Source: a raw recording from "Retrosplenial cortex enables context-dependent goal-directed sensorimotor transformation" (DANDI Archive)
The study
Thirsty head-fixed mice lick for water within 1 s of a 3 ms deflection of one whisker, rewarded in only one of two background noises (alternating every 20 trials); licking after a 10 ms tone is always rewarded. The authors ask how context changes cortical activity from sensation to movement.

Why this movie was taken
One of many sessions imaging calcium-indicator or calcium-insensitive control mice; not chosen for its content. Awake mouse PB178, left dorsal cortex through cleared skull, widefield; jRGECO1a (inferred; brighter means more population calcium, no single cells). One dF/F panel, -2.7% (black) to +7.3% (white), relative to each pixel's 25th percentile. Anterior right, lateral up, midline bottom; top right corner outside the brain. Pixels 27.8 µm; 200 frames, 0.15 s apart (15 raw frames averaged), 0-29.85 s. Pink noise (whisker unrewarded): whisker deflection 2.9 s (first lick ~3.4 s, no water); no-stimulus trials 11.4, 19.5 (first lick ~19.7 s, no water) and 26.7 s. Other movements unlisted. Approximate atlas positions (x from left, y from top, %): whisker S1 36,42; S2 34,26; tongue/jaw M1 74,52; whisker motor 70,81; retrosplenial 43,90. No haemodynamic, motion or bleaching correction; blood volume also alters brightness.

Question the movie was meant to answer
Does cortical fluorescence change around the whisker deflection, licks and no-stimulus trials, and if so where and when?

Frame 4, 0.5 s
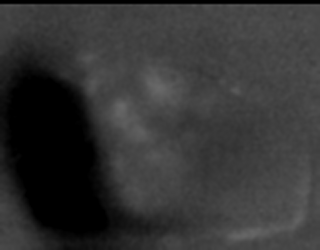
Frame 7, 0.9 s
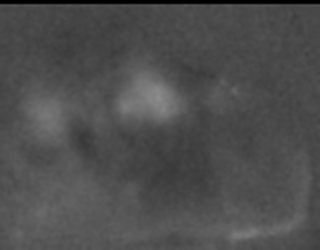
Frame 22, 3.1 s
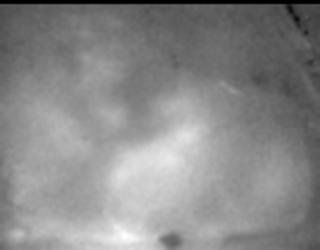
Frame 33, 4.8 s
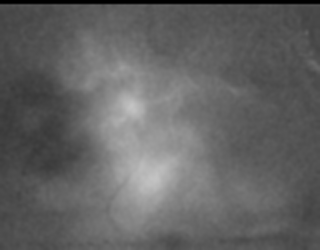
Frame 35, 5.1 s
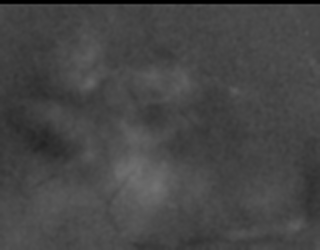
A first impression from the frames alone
Visual-retrosplenial silence recurs in nearly the same large territory about 17 s apart and pulses within each episode. Seen: the off-scale drops at 0.5 and 17.9 s share a kidney-shaped outline, a steep anterior edge and an anterior tail along the midline. Each drop comes and goes within one to three samples, and smaller drops at 0.8 and 26.4 s use part of the same territory. Established: awake mouse visual and retrosplenial cortex can share 5 Hz voltage bouts (PMC12894671), and transgenic jRGECO1a can halve in 110-180 ms (PMC6181368). Inference: a fixed thalamocortical or cortico-cortical module is switched off synchronously, and 0.15 s sampling aliases a faster rhythm. The drop goes well below the 25th-percentile level, so this territory would need substantial tonic calcium to lose. An optical cause remains possible.

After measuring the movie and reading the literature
Visual and midline cortex dim together in pulses
In both recordings of one awake mouse, calcium signal in the visual cortex and the neighbouring midline cortex repeatedly fell together and recovered within a fraction of a second; dips this large and this selective for the two areas were not seen in single recordings from three other indicator mice.

The decisive tests, spiking or EEG, the 100 Hz frames, reflectance and pupil video, could not be run. What follows is about fluorescence.

In this clip the visual cortex, with retrosplenial cortex beside the midline, lost signal and regained it within one or two 150 ms samples, several times in a row. The first reader saw this correctly. The two largest drops, at 0.45 and 17.85 s, share almost one outline (Jaccard 0.80; 10.5 mm2), while the rest of the cortex stayed level. Part of that sharp outline is the display floor. Smaller dips use parts of the territory, and some lie elsewhere.

Visual and retrosplenial dips coincided 11 times, against 2.1 expected from jitter that preserves bouts. In the second session of the same mouse it was 19 against 5.3. The pairing is selective: fast visual signal correlates with retrosplenial at 0.64 and 0.83, and at 0.32 or less with the other four areas measured.

Several measurements went against a strong reading. Fast rises were as frequent as dips (17 vs 21; 31 vs 29), so 'silence' is one phase of a fluctuation. Ten of 21 visual dips came without a retrosplenial one. With thresholds scaled to each recording, two of three other indicator mice also showed excess coincidence, and so did the calcium-insensitive control (19 vs 2.7), although there all areas moved together. An apparent link to low frontal activity also appeared in the control and is dropped. What remains particular to PB178, in 2 of 2 movies, is large size combined with selectivity. At -1% the other mice had only 12, 6 and 7 visual dips, with 2, 1 and 2 shared.

The best explanation, about 70%, is a bout of low-frequency population activity in the visual-retrosplenial network. The control's dips carry vessel and edge patterns, unlike these, but one control movie from another mouse leaves about 10% for an optical or movement cause. Drowsiness and individual hypersynchrony remain open. Averaging could not create a local drop, but it could alias a faster rhythm; 5 Hz would be cut to 30% and appear at 1.7 Hz. No clear spectral peak was seen in this movie. A thalamic switch, spike silencing and a fixed module are untested or only partly fit.

The nearest paper, PMC12894671, reports spontaneous and evoked 5 Hz voltage bouts in visual and retrosplenial cortex, with evoked bouts not detected in barrel or motor cortex. The source-paper passages found do not report this. The addition is modest: the calcium form, with deep troughs and a repeatable footprint, in one mouse.

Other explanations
1. Abnormal hypersynchrony in this individual: about 20%, overlapping with the above because it is also neuronal. For: both large-pulse movies come from PB178; session 2 swings by about 10% dF/F between successive samples. Against: published GCaMP6 epileptiform events are large bright flashes, typically absent from visual cortex (PMC5604087); stargazer seizures suppress V1 asynchronously (PMC5955878). Test needed: EEG; cannot be run.
2. Drowsiness or microsleep off-periods: about 15%, overlapping. Test needed: pupil, EMG or video; cannot be run. Frontal activity level was not a usable proxy.
3. Ripple-linked suppression: about 5%. Known to be strongest in RSC (PMC9876570); here V1 drops equally and in trains. Test needed: hippocampal LFP; cannot be run.
4. Optical, movement or haemodynamic artefact: about 10%. For: the control reaches -1.5% in the footprint core, in 5 frames below -1%, and has joint V1-RSC dips. Against: those come with vessel patterns and dark edges and corners and spread across the cortex. Test needed: reflectance or several control mice; only one control movie was available and it is from another mouse.
5. Widefield light scatter making RSC echo V1: unlikely as the whole story, since wS1 is nearer to the V1 sampling point (about 2.1 vs 2.6 mm, arithmetic) yet correlates much less, and V1 dips without RSC; partial spill remains possible.
6. Display scale: black is only -2.7%, so drops look total; values to -4.7% are present in session 2 on its wider scale.

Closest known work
Nearest: PMC12894671 (opened). Awake-mouse widefield voltage imaging: 5 Hz bouts in V1 and RSC, spontaneous and evoked; evoked bouts co-occur in V1 and RSC and were not detected in barrel or motor areas; median spontaneous V1 bout about 0.5 s after drug (480 ms in one passage, 540 ms in another); each evoked cycle depolarises then hyperpolarises the whole V1 population; mean V1-RSC lag about 18 ms. Same: the two areas, their selectivity, short bouts, lag within our resolution. Differs: voltage not calcium, frequency measured, passive viewing. Left as new: the calcium form with large sub-baseline troughs and a repeatable footprint in 2 of 2 movies of one mouse in a whisker/lick task.
PMC8018737 (opened): 5 Hz Vm and spike oscillations in V1; cites Einstein 2017 for spontaneous 3-5 Hz.
PMC9876570 (opened): awake-ripple deactivation, strongest in RSC.
PMC5955878 (opened): asynchronous V1 suppression in seizures.
PMC5604087 (opened): bright epileptiform events in GCaMP6 lines.
PMC6181368 (opened): Thy1-jRGECO1a lines; decay values not verified in the passages read.
PMC10790627 (not opened; abstract): 4-8 Hz synchrony between V1 and higher visual areas.

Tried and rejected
Global flicker: rejected. Blood volume alone: rejected on speed. Two isolated episodes: rejected. 'Silence' as one-sided: not supported, rises equal dips. Link to low frontal activity: dropped. V1-RSC coincidence unique to PB178: dropped after scaled thresholds showed it in 2 of 3 other mice and the control. Exclusive to this module: rejected; PB189's strongest fast dips are in S1/M1. Frequency: not recoverable. Searches for awake local off-periods in widefield calcium found nothing closer.
Averaging/excerpting: averaging 15 frames with no gap cannot create a localised drop, but it can alias a faster rhythm and hides its amplitude: a 2% sampled swing needs at least 3.1, 4.0 or 6.7% at 3.3, 4 or 5 Hz. Subtracting the 25th percentile shifts the zero, not the drop. Projection is not used. The display floor clips the depth and squares the outline. Two 30 s excerpts of long sessions cannot give the rate.

